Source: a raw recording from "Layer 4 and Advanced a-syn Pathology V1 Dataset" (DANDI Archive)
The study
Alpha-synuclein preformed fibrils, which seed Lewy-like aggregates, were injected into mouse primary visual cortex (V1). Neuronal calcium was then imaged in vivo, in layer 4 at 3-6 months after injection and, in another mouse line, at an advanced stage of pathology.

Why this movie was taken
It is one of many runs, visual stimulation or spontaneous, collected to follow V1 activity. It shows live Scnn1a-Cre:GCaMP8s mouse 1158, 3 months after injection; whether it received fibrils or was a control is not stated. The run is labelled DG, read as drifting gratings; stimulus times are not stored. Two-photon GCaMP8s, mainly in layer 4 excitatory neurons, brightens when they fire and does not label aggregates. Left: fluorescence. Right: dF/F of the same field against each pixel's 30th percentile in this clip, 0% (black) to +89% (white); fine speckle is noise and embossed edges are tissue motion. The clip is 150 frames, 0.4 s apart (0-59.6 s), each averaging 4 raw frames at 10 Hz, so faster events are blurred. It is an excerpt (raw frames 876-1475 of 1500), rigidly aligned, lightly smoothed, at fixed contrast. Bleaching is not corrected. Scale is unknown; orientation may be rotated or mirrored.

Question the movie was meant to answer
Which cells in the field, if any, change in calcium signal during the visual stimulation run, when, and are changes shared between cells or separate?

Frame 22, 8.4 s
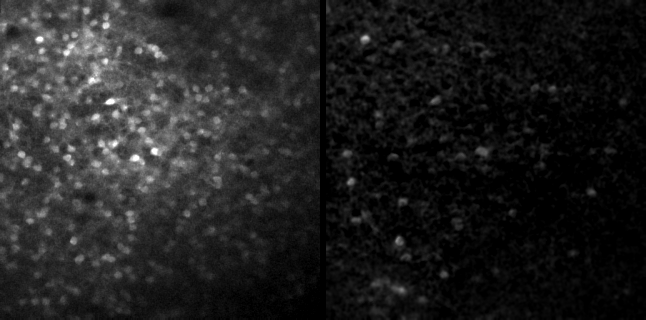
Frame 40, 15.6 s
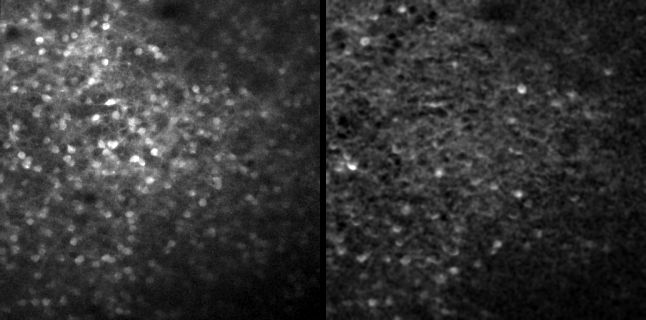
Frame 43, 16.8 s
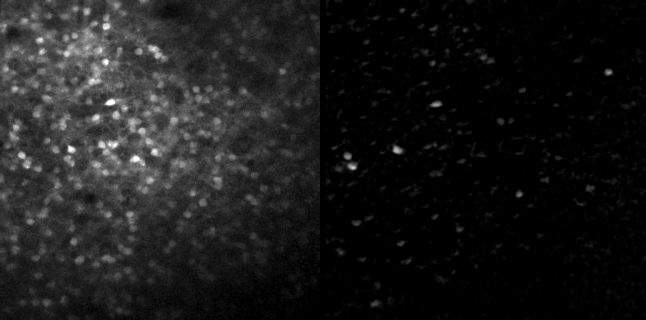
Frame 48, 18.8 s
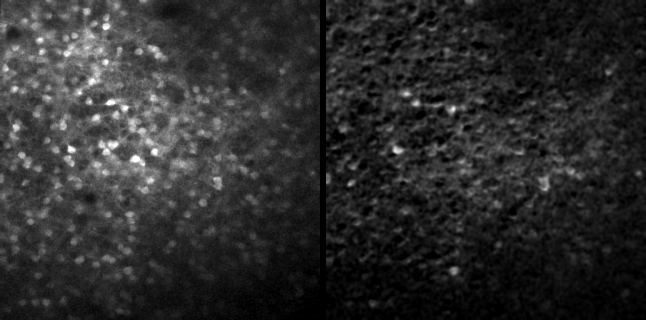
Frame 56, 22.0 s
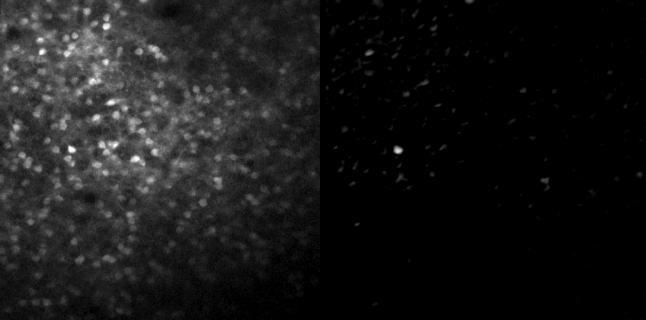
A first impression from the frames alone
A 12 s super-cycle may be nested in the 4 s rhythm: near-silent troughs followed by strong rises, every third beat. Listing the noted times together gives troughs near 2.4, 14.4, 26.4, 38.4 and 50.0 s and peaks near 4.0, 15.6, 28.0, 39.6 and 52.0 s. Both series are spaced by about 12 s over five cycles, and each peak follows its trough by about 1-2 s. Earlier notes described only the 4 s rhythm. Inference: the stimulus sequence may have a three-step or 12 s trial structure, every third grating may be stronger for this field, or a slow 0.08 Hz arousal or vasomotor process may add to the 4 s drive. Caveats: a deep trough at 42.8 s and off-beat rises at 18.8, 34.4 and 46.8 s do not fit, the 2.4-4.0 s cycle is weak, and the times were picked by eye.

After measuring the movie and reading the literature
Every-third-beat dips in one visual cortex clip
In one minute-long clip of mouse visual cortex the whole field beats about every 4 seconds and its four deepest dips fall 12 seconds apart, but no other clip clearly shows this and there is no clear 12-second line in the spectrum, so chance variation in beat size is the likeliest reading and a weak slow cycle is not excluded.

Three tests this claim needs could not be run: the full 1500-frame recording, alignment to the gratings, and comparison with running, pupil or vessels.

Layer 4 of visual cortex in this clip brightens and dims as a whole about every 4 s. The first reader proposed a 12 s cycle on top, with a near-silent dip and strong rise every third beat. Four of the five named dips are the deepest in the clip, at 14.4, 26.4, 38.4 and 50.0 s, each followed by a rise of 33-35 points. Nearly all 239 measured cell spots take part, as does the neuropil, and residual shift does not explain them. The fifth, at 2.4 s, is shallow; an off-beat rise at 30.4 s is as large; and the peaks themselves show no every-third-beat pattern. The blackness of the dips is partly display.

Is it a cycle? Shuffling the beats, the spacing is unlikely by chance: p=0.026 after correcting for three measures and periods of two to six. It survives changes of window and detrending. But the period was chosen from this clip, which holds only five cycles. A 12 s spectral component is no larger than surrogates give (p=0.22), and one half of the clip hardly predicts the other (r=0.19).

It repeats in none of five other clips after correction. One other mouse gives an uncorrected hint (p about 0.03), and the same mouse's other grating clip has a near-hint in rise size (p=0.059). That sibling clip would have shown an 8% dip, about the size here, but not a 5% one; the remaining clips were less sensitive. So a weaker cycle is not excluded.

A repeating three-step stimulus should bring back similar cells every third beat. Similarity is not raised in any of six clips, though one pair of beats 12 s apart did match.

The best reading, an inference, is a stimulus-linked 4 s rhythm of varying size, with deep dips spaced evenly by luck (about 0.65). The rhythm is clear in four of five grating clips and weak in the spontaneous clip and one grating clip. Shared variability is known: PMC5519560 reports coherent neuropil fluctuations beyond the stimulus, PMC4534383 shared gain and offset. Only the spacing in one clip would be new. The record reports no rhythm, no source paper was found, and treatment is not stated, so nothing bears on fibrils.

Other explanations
(1) Fixed three-step or 12 s stimulus structure, about 0.08. For: even dip spacing. Against: cell-pattern similarity at three beats is not raised in any of 6 clips (p=0.27-1.0; 0.70 here); the five named peaks share almost no pattern (mean r 0.02); the sibling DG clip lacks an effect of this size; deep dips sit near 10 s modulo 12 of run time in 9147 against 6 s here. One pair 12 s apart, 13.6 and 25.6 s, did match (r 0.32). The stimulus log is needed.
(2) Slow 0.08 Hz arousal or vasomotor process, about 0.15. For: field-wide, in dip depth. Against: 1/12 Hz amplitude p=0.22, split-half r 0.19, nothing in the spontaneous clip, where sensitivity was poor. Cause untested: no pupil, running or vessel measure.
(3) Motion, focus, processing or display, about 0.07. Against: shift r -0.06 and the change is in fluorescence. Averaging 4 raw frames (0.4 s) cannot create a 12 s period by itself unless faster signals alias, which was not testable at 10 Hz here; the 30th-percentile cut-off makes dips look silent; the 60 s excerpt holds only five cycles, so it can readily create apparent periodicity. Axial motion is not excluded (neuropil-sharpness r -0.61, also expected from a changing haze).

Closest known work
Nearest: PMC5519560 (opened, passages): mouse V1 neuropil responds strongly to moving gratings, and its stimulus-independent fluctuations are coherent over at least 200 um. Same: field-wide neuropil signal with shared variability. Differs: layer 2/3, OGB or GCaMP6s, no three-beat nesting in the passages read. Left as new: only the even 12 s spacing of four dips in one clip, which is not established as a cycle.
PMC4534383 (opened, passages): V1 response variability is shared, as gain and offset. Differs: spike counts, no every-third-trial period in the passages read.
PMC11023696 (opened, passages): a 0.25 Hz oscillating stimulus entrains vasomotion in awake mice; spontaneous vasomotion is near 0.1 Hz. Differs: vessel signal.
PMC8643497 (opened, passages): alpha-synuclein fibrils raise S1 activity. Differs: area and layer, no rhythm in the passages read.

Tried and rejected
Mod-3 waveform fold (marginal); autocorrelation (highest at 12 s, but p about 0.1); spectral surrogate (no line); split-half (r 0.19) and cycle-to-cycle correlation (0.26 here, -0.16 in 979); corrected trough, rise and peak tests (p=0.026 here, none elsewhere); cell patterns at three beats (none); residual shift (none). An injected 12 s waveform was missed by the fold test in 979 and 850 even at 8% and found in 9147 at 6%; adding dips to 9147 could also weaken its own hint. Pattern repeats at 36 s here and 32 s in 9147 were not tested for significance, so no stimulus order is claimed. Combining DG clips by Fisher: p=0.051 with this clip, 0.34 without. Only raw frames 876-1475 were available.

